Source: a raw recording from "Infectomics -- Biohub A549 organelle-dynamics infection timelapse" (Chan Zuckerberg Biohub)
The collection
Live A549 human lung adenocarcinoma cells carrying fluorescent reporters were imaged in 3D over time on Mantis, a combined label-free and light-sheet microscope, to follow organelle dynamics during infection. With this marker there are 30 Zika virus fields (five wells) and 6 uninfected fields (one well). Nobody chose this field for what it shows, so it may be uneventful; fields of one well can overlap and are not independent replicates.
This movie: Zika virus, MOI 5. Left, fluorescence: green is G3BP1, a cytosolic protein that gathers in stress granules; magenta is pAL17, a viral infection reporter. From general knowledge, not the record, such flavivirus sensors are anchored in the endoplasmic reticulum and move into the nucleus once the viral protease cuts them. Right, label-free phase of the same field, one plane. 55 frames, 30 min apart, about 3 to 30 h after infection (start time taken from the archive); 0.227 µm per pixel. Fluorescence is a projection that may miss part of the cells' depth, shown at fixed contrast with gamma 0.7; the brightest parts can saturate. Bleaching, drift and focus are uncorrected.

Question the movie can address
Do the distributions of G3BP1 and the infection reporter, and the cells' appearance, change over this period, and in which cells?

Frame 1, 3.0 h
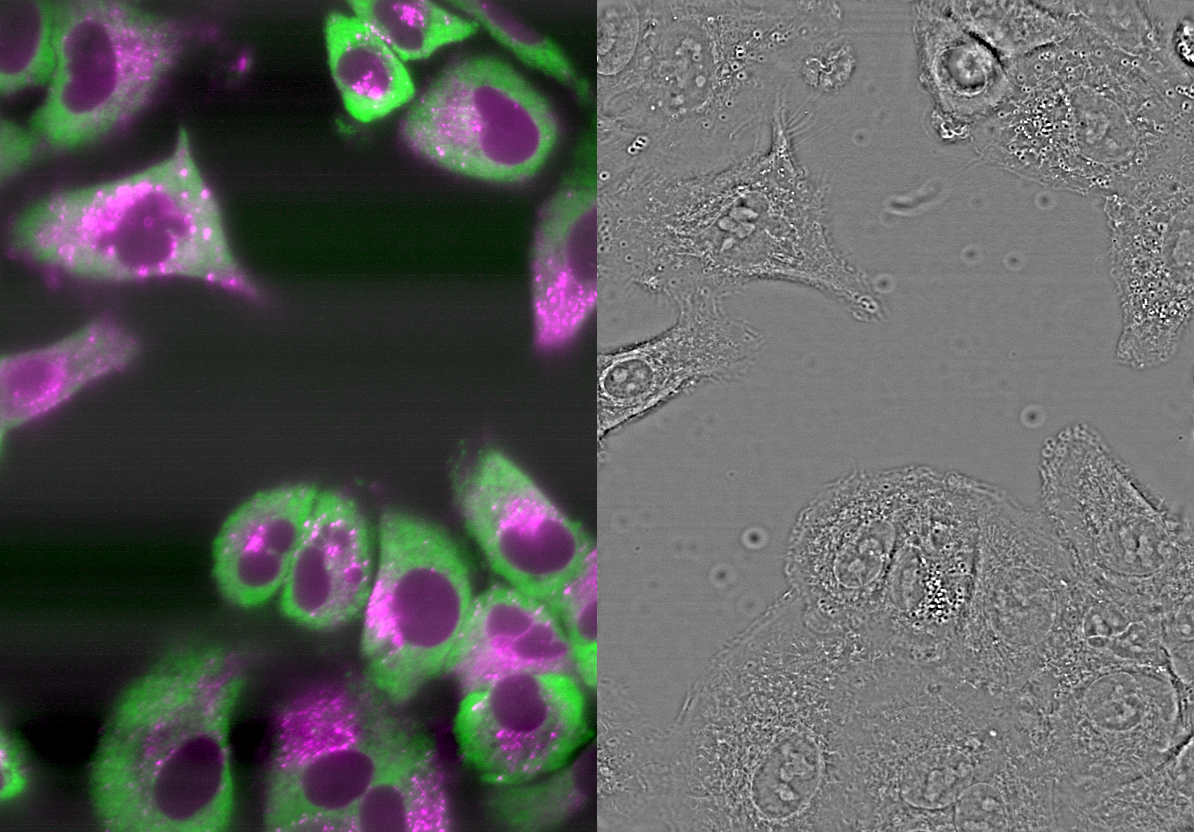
These A549 lung carcinoma cells are at an early stage of Zika virus exposure, and most or all appear not to have switched on either reporter response. In general, the virus enters by endocytosis, and its RNA is translated at the endoplasmic reticulum (ER) into a polyprotein that the viral NS2B-NS3 protease helps cut. If pAL17 works like similar sensors, that protease would also free it from the ER to enter the nucleus. G3BP1 separately reports stress: when translation initiation stalls, it condenses with untranslated mRNA into granules, though flaviviruses are known to restrain this in other work.

At 3 h, G3BP1 is spread through the cytosol and largely kept out of the nuclei, with no clear stress granules, so translation is probably not broadly arrested. pAL17 is concentrated beside the nuclei, as expected for uncut, membrane-held sensor, but also in bright puncta, perhaps reporter aggregates or lysosomes. Its faint nuclear signal may be out-of-focus light or a little free reporter, so it does not establish infection. Reporter levels already differ between cells, making each cell's own change the useful measure. Phase shows mostly spread, attached cells with distinct nucleoli, bordering a cell-free gap; several hold dense clusters of droplets or vesicles, which at this time cannot be attributed to virus.

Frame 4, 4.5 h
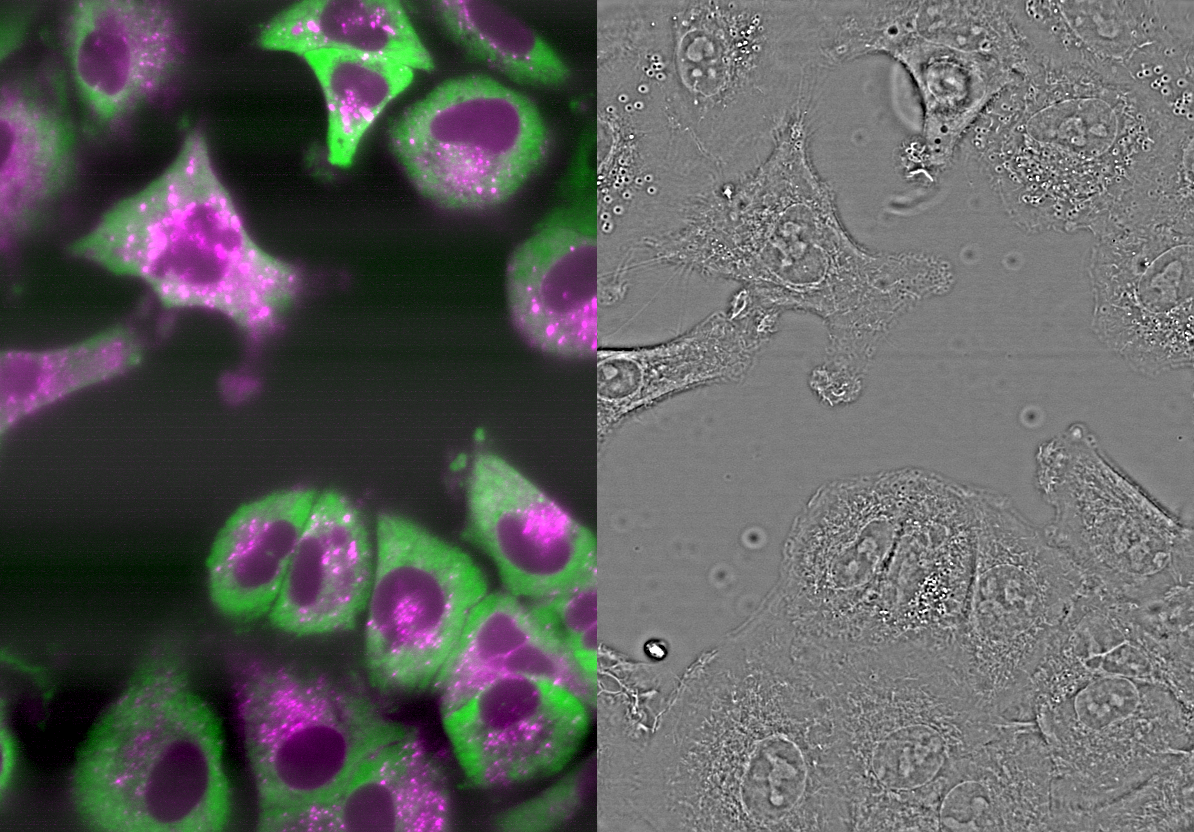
The cells are mainly moving and remodelling their edges, with neither reporter giving a clear infection response yet. The cell at the gap changes its leading direction within each half hour, throwing out and withdrawing protrusions, and ends with a ruffled lobe reaching into the open space. Such turnover, probably driven by actin assembly and contraction, is ordinary for A549 cells with free edges.

The compact, G3BP1-rich cell briefly holds round vacuoles that exclude G3BP1 at 3.5 h, near a ruffling edge. They are probably macropinosomes, fluid swallowed as ruffles fold back, rather than viral damage.

pAL17 bodies shift with these shape changes. In one cell of the lower colony, a cluster beside the nucleus comes to overlie it by 4.0 h and remains there. It stays patchy instead of filling the nucleus, so in this projection it fits membrane-bound reporter above or below the nucleus better than cleaved, freed sensor. G3BP1 remains diffuse, without clear stress granules.

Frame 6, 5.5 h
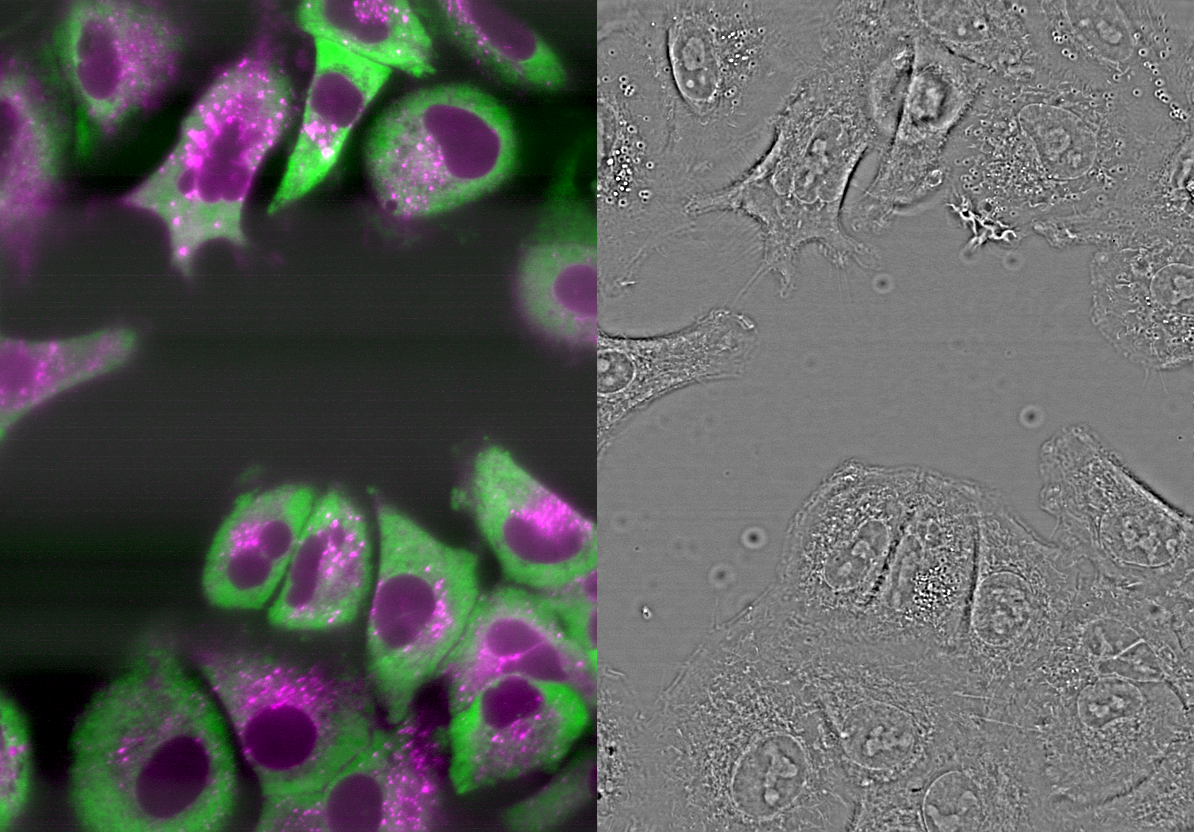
The gap cell abandons its advance into the open space and moves back toward the upper colony, while neither reporter gives a clear infection response. Its ruffled lobe is gone by 5.0 h, leaving short, concave-sided points. By 5.5 h its body and nucleus have shifted back beside the compact G3BP1-rich cell, which has itself stretched into a tapered shape. Contraction between remaining adhesions probably pulls the failed protrusion in.

The large round cell ruffles strongly at its gap-facing edge from 5.0 h, and by 5.5 h a small vacuole excluding G3BP1 lies just inside, again consistent with macropinocytosis.

In the lower colony, the pAL17 cluster that overlay one nucleus moves off to its side between 5.0 and 5.5 h, leaving the nucleus even and dim. This supports membrane-bound reporter passing above or below it, rather than cleaved sensor inside. A neighbour's nucleus now looks split by pAL17, but phase still shows a single oval nucleus, so overlap is likelier than division. G3BP1 remains diffuse.

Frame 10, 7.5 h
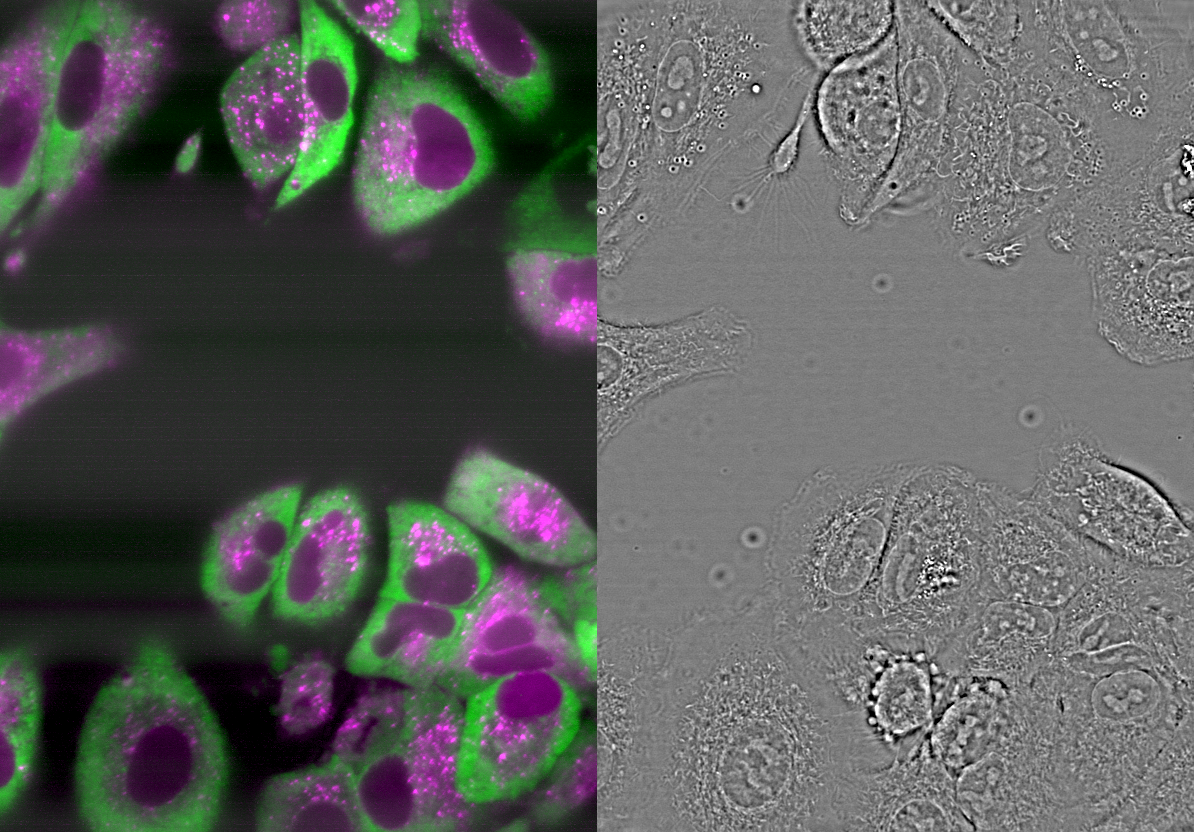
The lower colony is cycling despite virus exposure. One cell rounds by 6.0 h and loses the boundary keeping G3BP1 out of its nucleus, as expected when the envelope breaks down. By 6.5 h it is two round daughters, and by 7.0 h both have nuclei that exclude G3BP1 and are respreading. A neighbour's nucleoli fade by 7.0 h, and two blebbing bodies replace it at 7.5 h, probably late division rather than death. Reporter mixing during mitosis must not be read as sensor cleavage.

The gap cell pulls its body into the upper colony, leaving a thin tail with a G3BP1-containing bulb. Near it a separate round cell full of pAL17 puncta appears at 7.0 h, close to where phase had shown an out-of-focus round body, so it may have settled from above.

The cell at the gap's far edge shows small G3BP1 foci from 6.0 h, fewer by 7.5 h: possibly transient stress granules, in one cell only. In an undivided cell near the lower edge, nuclear pAL17 rises evenly by about half between 6.0 and 7.5 h, perhaps the first cleaved sensor, though still faint. The "split" nucleus persists, with a cleft now in phase, so a lobed or double nucleus is likelier than my earlier overlap.

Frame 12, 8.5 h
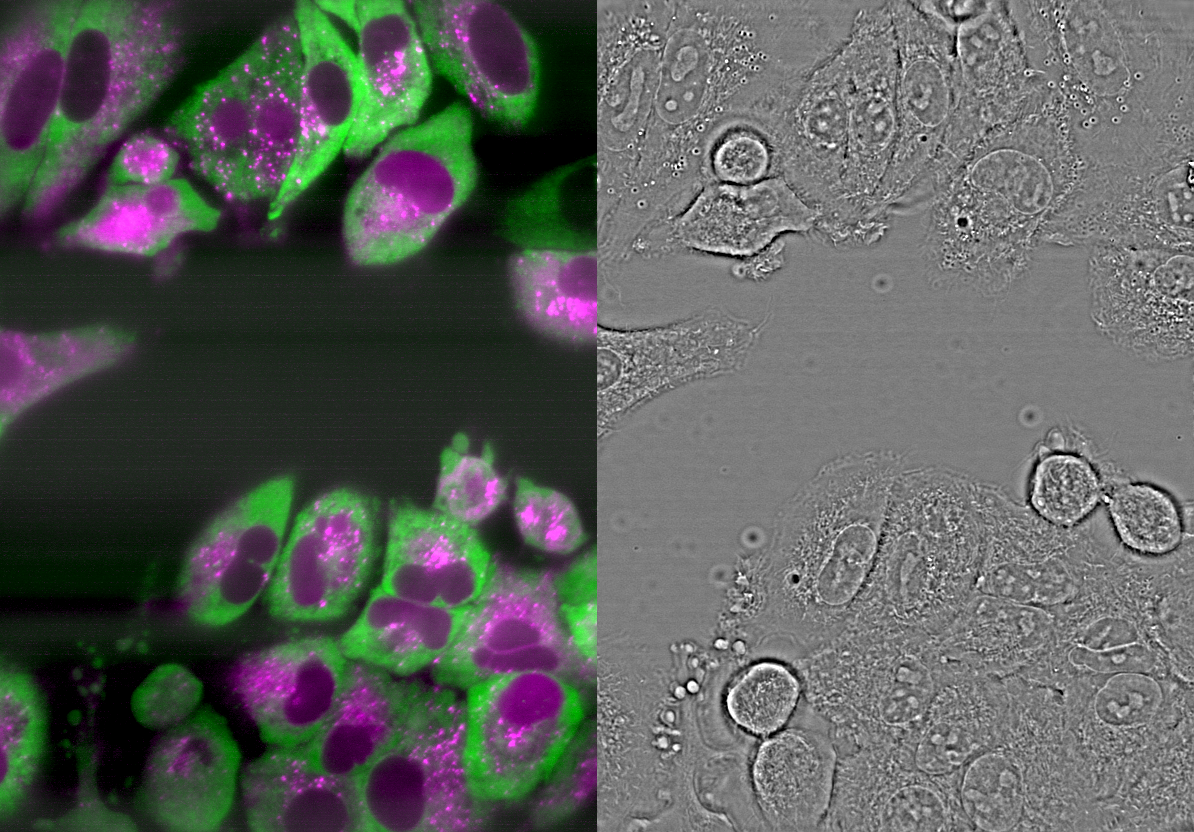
Cell division now dominates the field, while one undivided cell gives the first fairly convincing infection signal. Near the lower edge, its nucleus stays intact but has gained pAL17 evenly, to about 1.7 times its 6.0 h level by 8.5 h, which fits cleaved sensor entering it. In other A549 work a similar Zika sensor became nuclear from about 8 to 9.5 h (PMC5850402).

The two blebbing bodies in the lower colony have respread by 8.0 h as flat cells whose nuclei exclude G3BP1, confirming late division rather than death. Two more cells enter mitosis. The large spread cell beside that colony rounds by 8.0 h, with G3BP1 reaching its centre where the nuclear boundary has gone, and by 8.5 h two bodies lie side by side. G3BP1-containing beads beside them are probably cytoplasm left on retraction fibres. The colony's gap-edge cell rounds too, then becomes two blebbing bodies joined by a narrow bridge, fitting cytokinesis.

In the upper colony, the tail-and-bulb gives way to a round body and a cell spreading into the gap. They may be daughters of the gap cell, but their unequal sizes and unseen separation leave this open. Their punctate neighbour flattens, revealing two nuclei. Elsewhere pAL17 remains mostly beside nuclei, and no new stress granules are clear.

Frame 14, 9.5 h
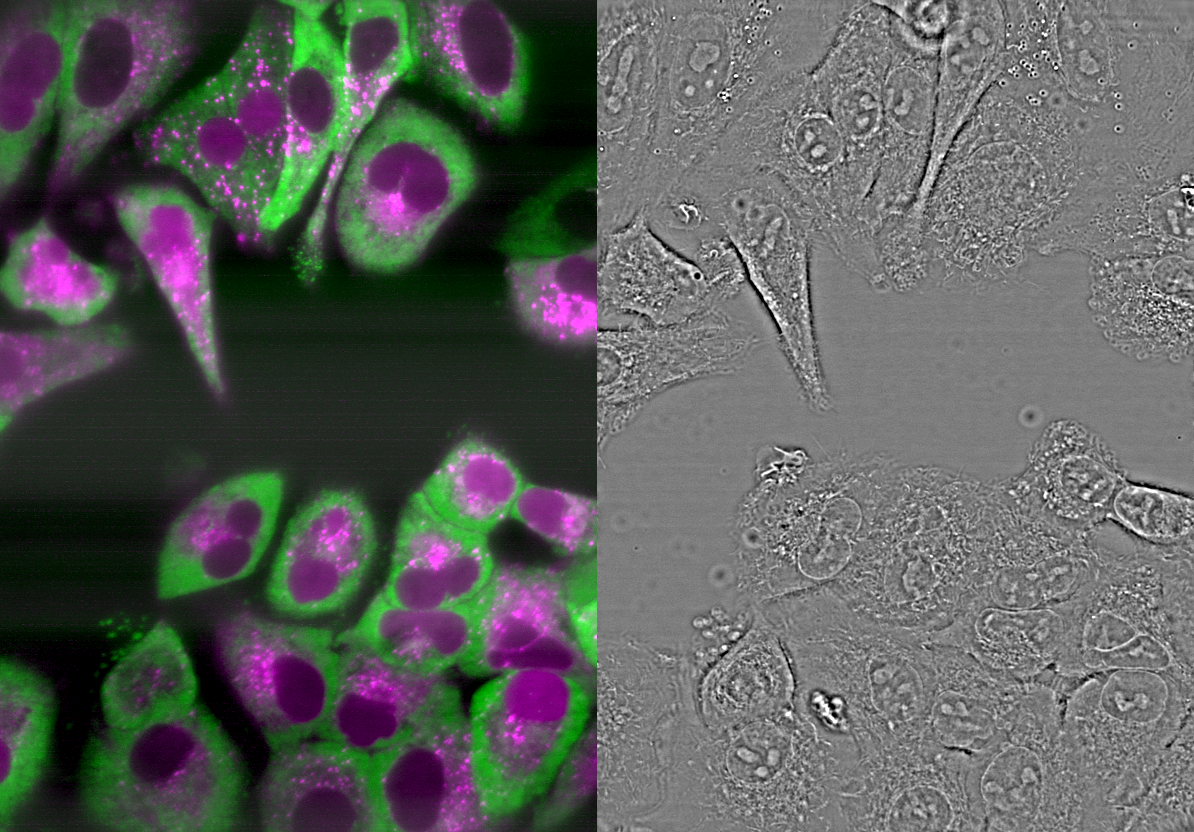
The newly divided cells are returning to interphase and moving apart, while pAL17 keeps entering the nucleus of the undivided lower-edge cell. In the upper colony, the round body flattens by 9.0 h and is joined to its neighbour by a G3BP1-containing bridge. By 9.5 h they have separated, one drawn into a wedge that reaches into the gap. This strengthens the case that they are the gap cell's daughters, though the division itself went unseen.

Both lower pairs respread. The gap-edge daughters regain nuclei that exclude G3BP1 by 9.0 h but remain in contact. Their nuclei are several times richer in pAL17 than those of the other lower daughters, which re-form dark, so retention after mitosis is not general and early cleavage is plausible; overlying membrane could contribute. The other pair respreads unevenly, one sister lagging.

A G3BP1-rich upper cell stretches a thin process to a ruffled lobe; the granular G3BP1 there is probably cytoplasm in small protrusions, not stress granules. The large round cell's nucleus gains a cleft filled by pAL17, suggesting membrane indents or crosses it.

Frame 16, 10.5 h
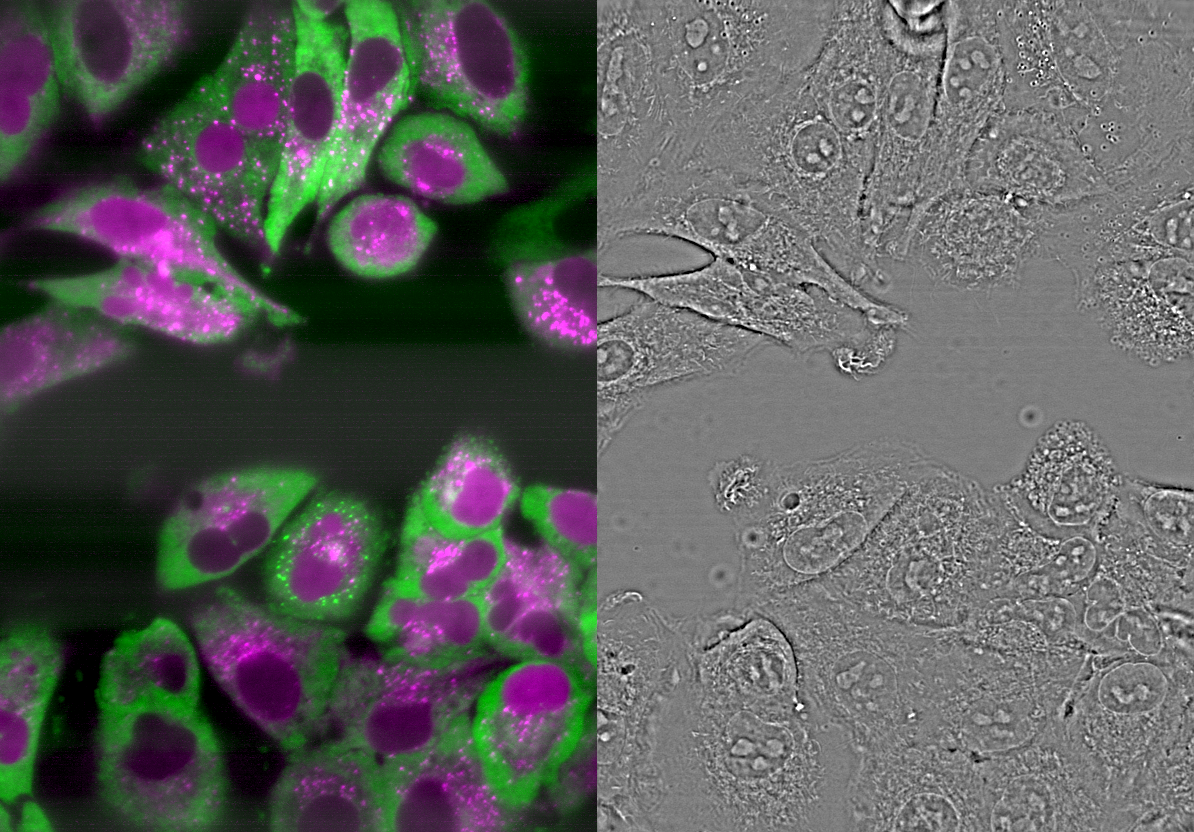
One cell in the lower colony has assembled stress granule-like foci, the clearest G3BP1 response so far. This rounded-oval cell near the gap holds mostly diffuse G3BP1 at 9.5 h, perhaps a few edge puncta at 10.0 h, and many bright cytoplasmic foci by 10.5 h, while its neighbours stay smooth. Translation has probably stalled there, letting G3BP1 condense with mRNA. Viral double-stranded RNA activating PKR could do this, but so could unrelated stress. Its nuclear pAL17 has crept up by roughly 40% since 8.5 h without division, so low-level cleavage, and hence infection, is possible. The undivided lower-edge nucleus has now about doubled its pAL17, yet that cell's G3BP1 stays diffuse.

Division continues. The large round cell with the cleft nucleus rounds up by 10.0 h, with a central chromosome-like bar, pAL17 displaced around it and retraction fibres at its rim; by 10.5 h it is two respreading daughters. Their nuclear pAL17 is ambiguous so soon after mitosis.

The lower colony's lagging sister now has a nucleus that excludes G3BP1. The two probable gap-cell daughters elongate alongside each other with ruffling tips, while the neighbouring G3BP1-rich cell retracts its thin process.

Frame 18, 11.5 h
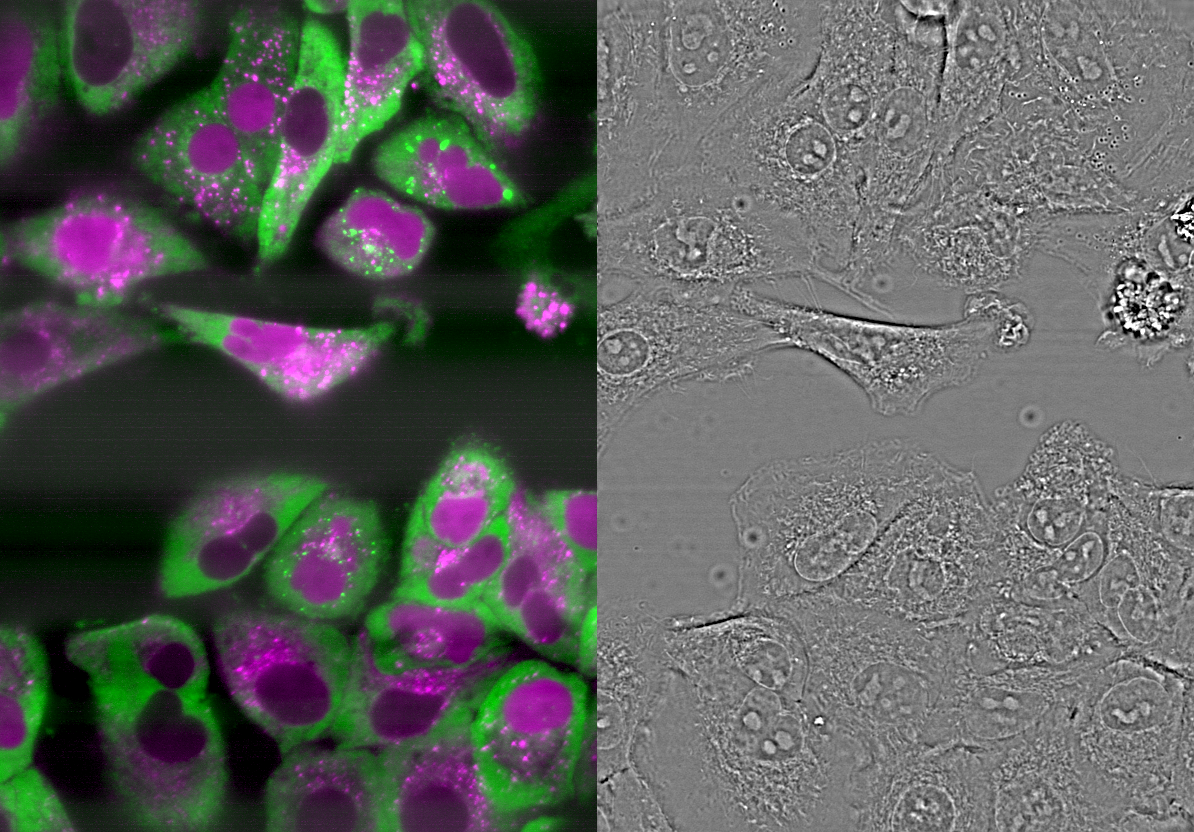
Stress granule-like foci now form in two sister cells of the upper colony and persist, in fluctuating number, in the lower-colony cell. The two daughters born at about 10.5 h start with diffuse G3BP1. The one nearer the gap holds many foci by 11.0 h, and its sister gains coarser ones by 11.5 h. Sharing the response soon after division suggests an inherited state, perhaps viral RNA sensed through PKR. Their re-formed nuclei are lobed, but so are many nuclei in uninfected fields of this line, so lobing is no sign of a faulty mitosis. pAL17 now fills these nuclei more evenly and well above the level of most newborn daughters here, which favours cleaved sensor over simple retention. The undivided lower-edge nucleus, now about 2.5 times its 6.0 h level, is the cleanest case.

At the upper colony's gap edge, the cell that had transient G3BP1 foci at 6-7 h collapses by 11.0 h into a rough, refractile body of pAL17 clumps with little G3BP1 left. It is probably dying; the cause is unknown.

The probable gap-cell daughters separate: one compacts around its pAL17-rich nucleus, while the other, with a lobed nucleus, spreads into the gap.

